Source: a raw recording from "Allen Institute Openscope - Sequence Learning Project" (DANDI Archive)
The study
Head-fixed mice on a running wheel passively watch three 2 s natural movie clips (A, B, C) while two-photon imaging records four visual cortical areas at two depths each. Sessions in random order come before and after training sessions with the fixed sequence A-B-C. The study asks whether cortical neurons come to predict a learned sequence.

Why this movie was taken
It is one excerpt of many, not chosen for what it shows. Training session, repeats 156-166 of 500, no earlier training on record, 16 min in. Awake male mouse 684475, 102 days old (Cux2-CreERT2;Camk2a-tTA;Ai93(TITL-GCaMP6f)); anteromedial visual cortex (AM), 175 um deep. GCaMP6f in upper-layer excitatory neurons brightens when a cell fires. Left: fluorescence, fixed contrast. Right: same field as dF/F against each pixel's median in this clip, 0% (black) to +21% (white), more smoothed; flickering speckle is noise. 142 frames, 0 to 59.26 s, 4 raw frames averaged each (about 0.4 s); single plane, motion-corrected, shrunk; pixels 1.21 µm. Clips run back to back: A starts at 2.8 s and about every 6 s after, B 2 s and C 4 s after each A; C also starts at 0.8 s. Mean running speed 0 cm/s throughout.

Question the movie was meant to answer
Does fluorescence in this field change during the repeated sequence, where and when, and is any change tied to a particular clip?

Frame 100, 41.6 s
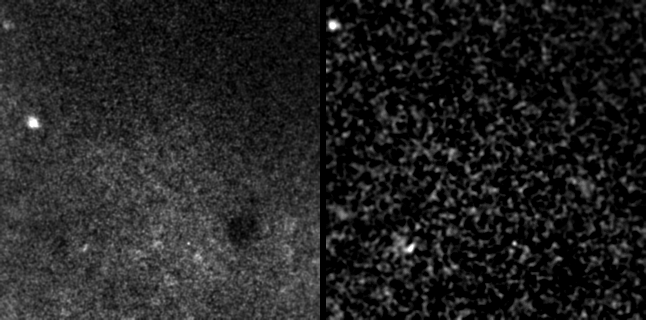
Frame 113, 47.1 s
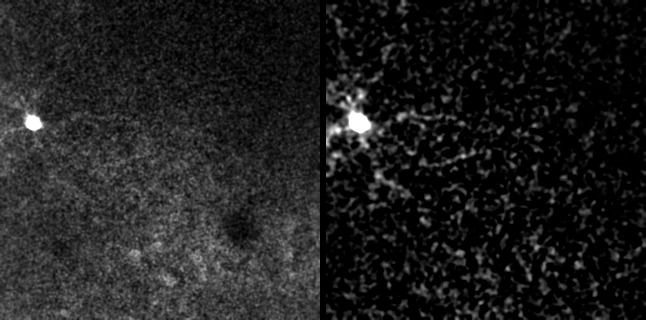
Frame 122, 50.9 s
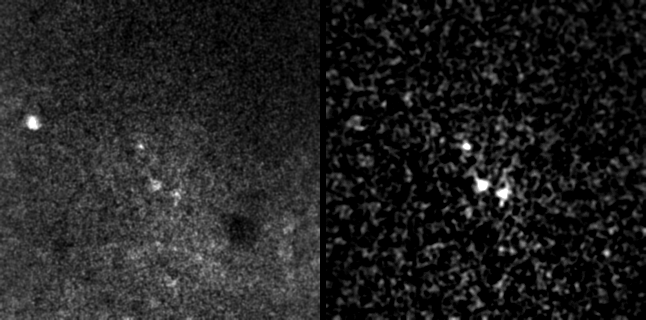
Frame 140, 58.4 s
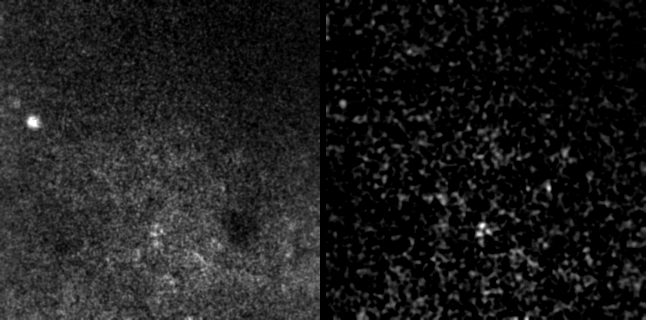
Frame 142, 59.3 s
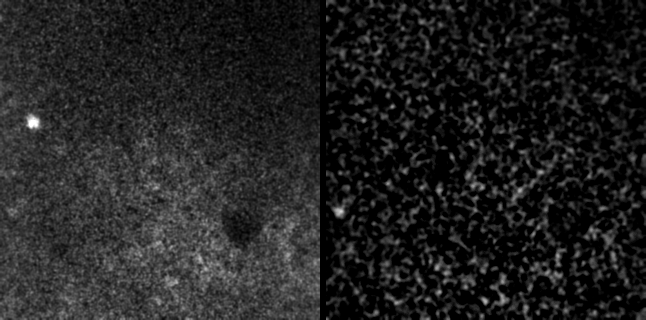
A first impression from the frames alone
A persistently bright, otherwise unresponsive cell bursts once, lighting beaded processes about 100 µm long, and recovers over seconds. Seen: the cell stays near its own median through about seven cycles, then saturates dF/F at 47.1 s. Short processes radiate from it and at least two thin beaded strands run toward the centre. The strands fade first, while the soma is still raised at 48.8 s. The vessel stays put and the rest of the field does not brighten. Known: bursts with back-propagating or dendritic spikes can fill dendrites with calcium, and excess GCaMP can buffer calcium and alter cell physiology. Inference: a living cell with excess indicator or altered calcium handling that reports only very large events. The beading and star-like outline also leave open a non-pyramidal neuron, a stressed neuron with varicose dendrites, or a glial calcium event. None of these is expected from a simple autofluorescent body. One event cannot tie it to the A-to-B change.

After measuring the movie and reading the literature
A very bright neuron fires one strong burst
A neuron that is always far brighter than its neighbours brightened strongly once in a minute and briefly showed at least one branch, most likely an ordinary burst of firing made visible by an unusually large amount of calcium indicator, though the cause was not tested.

This is one event in one cell. There is no spike recording, stain or full session, so the cause is untested.

The cell near the left edge is the brightest static object in all three movies of this mouse, on days 101, 102 and 107. It stands at least 374 to 581 units above its surround, where the median of the top 50 peaks is 38 to 54. Its core is clipped by the display.

At 47 s it brightens on its unsaturated flank by 31 times the noise. The largest value elsewhere in the minute is 3.2. Nothing moved and the rest of the field does not brighten.

At least one long filament lights up with it. An automatic path search ranks this frame first of 142 at 100 px, and no more than 1 of 100 other starting points in the frame does as well. The same search on 23 other large events in four movies finds nothing comparable. Tests with drawn lines show that it finds strands of this strength in roughly 13 to 18 of 20 frames and misses fainter ones. Against this, the search fails at 40 to 55 px, so the link to the soma is inferred. The south-east strand is the strongest, the lower is marginal, and the upper is not established. The beads are no stronger than speckle. The claim that strands fade before the soma is not established.

The simplest reading is a burst of spikes in a living neuron whose heavy indicator load made its dendrites visible. Decay resembles eight other cells, with one slightly raised frame. That 0 of 23 other large events light a filament shows that a large somatic signal is not enough. Indicator load could explain this, but so could an unusual dendritic event, and these data cannot tell them apart. A cell in another mouse that seemed to show processes did not pass the search.

A cell that reports only very large events is not shown. It had no burst in two other clips, but three minutes is short, and small events would be hidden. In this genotype most small spike events are missed in such imaging.

The nearest work opened describes nucleus-filled GCaMP neurons with weak responses. Filling cannot be judged here. Only one of nine B onsets is followed by a response, so no tuning can be claimed. The record mentions none of this, and no paper was found. Averaging four raw frames could hide onset order but could not create the event. Raw-rate traces over the whole session would settle how often it fires.

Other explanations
Rivals 1 and 2 overlap the best explanation. 1) Unhealthy or nucleus-filled, hyporesponsive neuron with a rare large event (about 0.2). For: extreme brightness in 3 of 3 movies, no event in 2 of 3, slightly raised second frame of decay. Against: otherwise ordinary decay; filling untestable under the clipped core. 2) Dendritic or plateau spike beyond back-propagation (about 0.12). For: filament in this event and in 0 of 23 controls. Against: indicator load explains that equally well; no rise order at 0.42 s per frame. 3) Non-pyramidal neuron (about 0.05). For: star outline. Against: excitatory upper-layer driver; basal dendrites also look star-like. 4) Glial event (about 0.02). For: star outline. Against: rise within about one frame, about 60% lost by the next, neuronal driver, filament about 90 um. 5) Axial displacement (under 0.02). Against: shift <=0.1 px, image correlation normal. 6) Autofluorescent body, scan bleed or saturation halo (under 0.02). Against: several directions, uneven spokes. 7) Epileptiform event (under 0.01). Against: field mean not raised. 8) Filament is speckle: about 0.05 for all filaments together; likely for the continuity of the upper strand, possible for the lower.

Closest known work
Nearest opened: PMC9699699 (passages): nucleus-filled GCaMP neurons, including transgenic GCaMP6f tissue, show reduced responses and abnormal spontaneous calcium. Same: possible overloaded neuron, few events. Differs: population results with filling measured; here filling cannot be measured and decay is near that of other cells. PMC8979587 (passages): back-propagating spikes evoke calcium in many but not all L2/3 dendrites; same cell class, but with patch recording. PMC8060029 (passages): same genotype with spikes recorded; most small spike events go undetected in population-type imaging; only nucleus-excluded cells used. PMC5604087 (passages): epileptiform events in 1 of 7 Cux2;Camk2a-tTA;Ai93 mice, wide-field, unlike this single-cell event. Abstract only: PMC6974354, L5 soma and dendrites co-active in awake V1; PMC5904127, GCaMP disturbs L-type channels. Left as new: only this one example, in AM, of a persistently bright cell with one event.

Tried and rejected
Motion and whole-field brightening: rejected. All filaments as speckle: rejected at 85-100 px reach, but not at 40-55 px. Averaging and projection: each frame is a mean of 4 raw frames in a single plane, with no projection; averaging hides onset order and shortens nothing, and cannot create a one-frame rise 31 times the noise. Smoothing plus dF/F scaling does make speckle look like beads and short strands; the filament test used the left panel and holds at three smoothings. Excerpting: one minute of a 50-minute session, so 'once' and 'otherwise unresponsive' apply only to these clips. Beading, strands fading first: not above noise. Abnormal soma decay: slight only. Tie to B: 1 of 9 B onsets is followed by a response. Visible processes in another mouse's cell: not confirmed. Checks returned no output and were rerun smaller as 36 and 37.

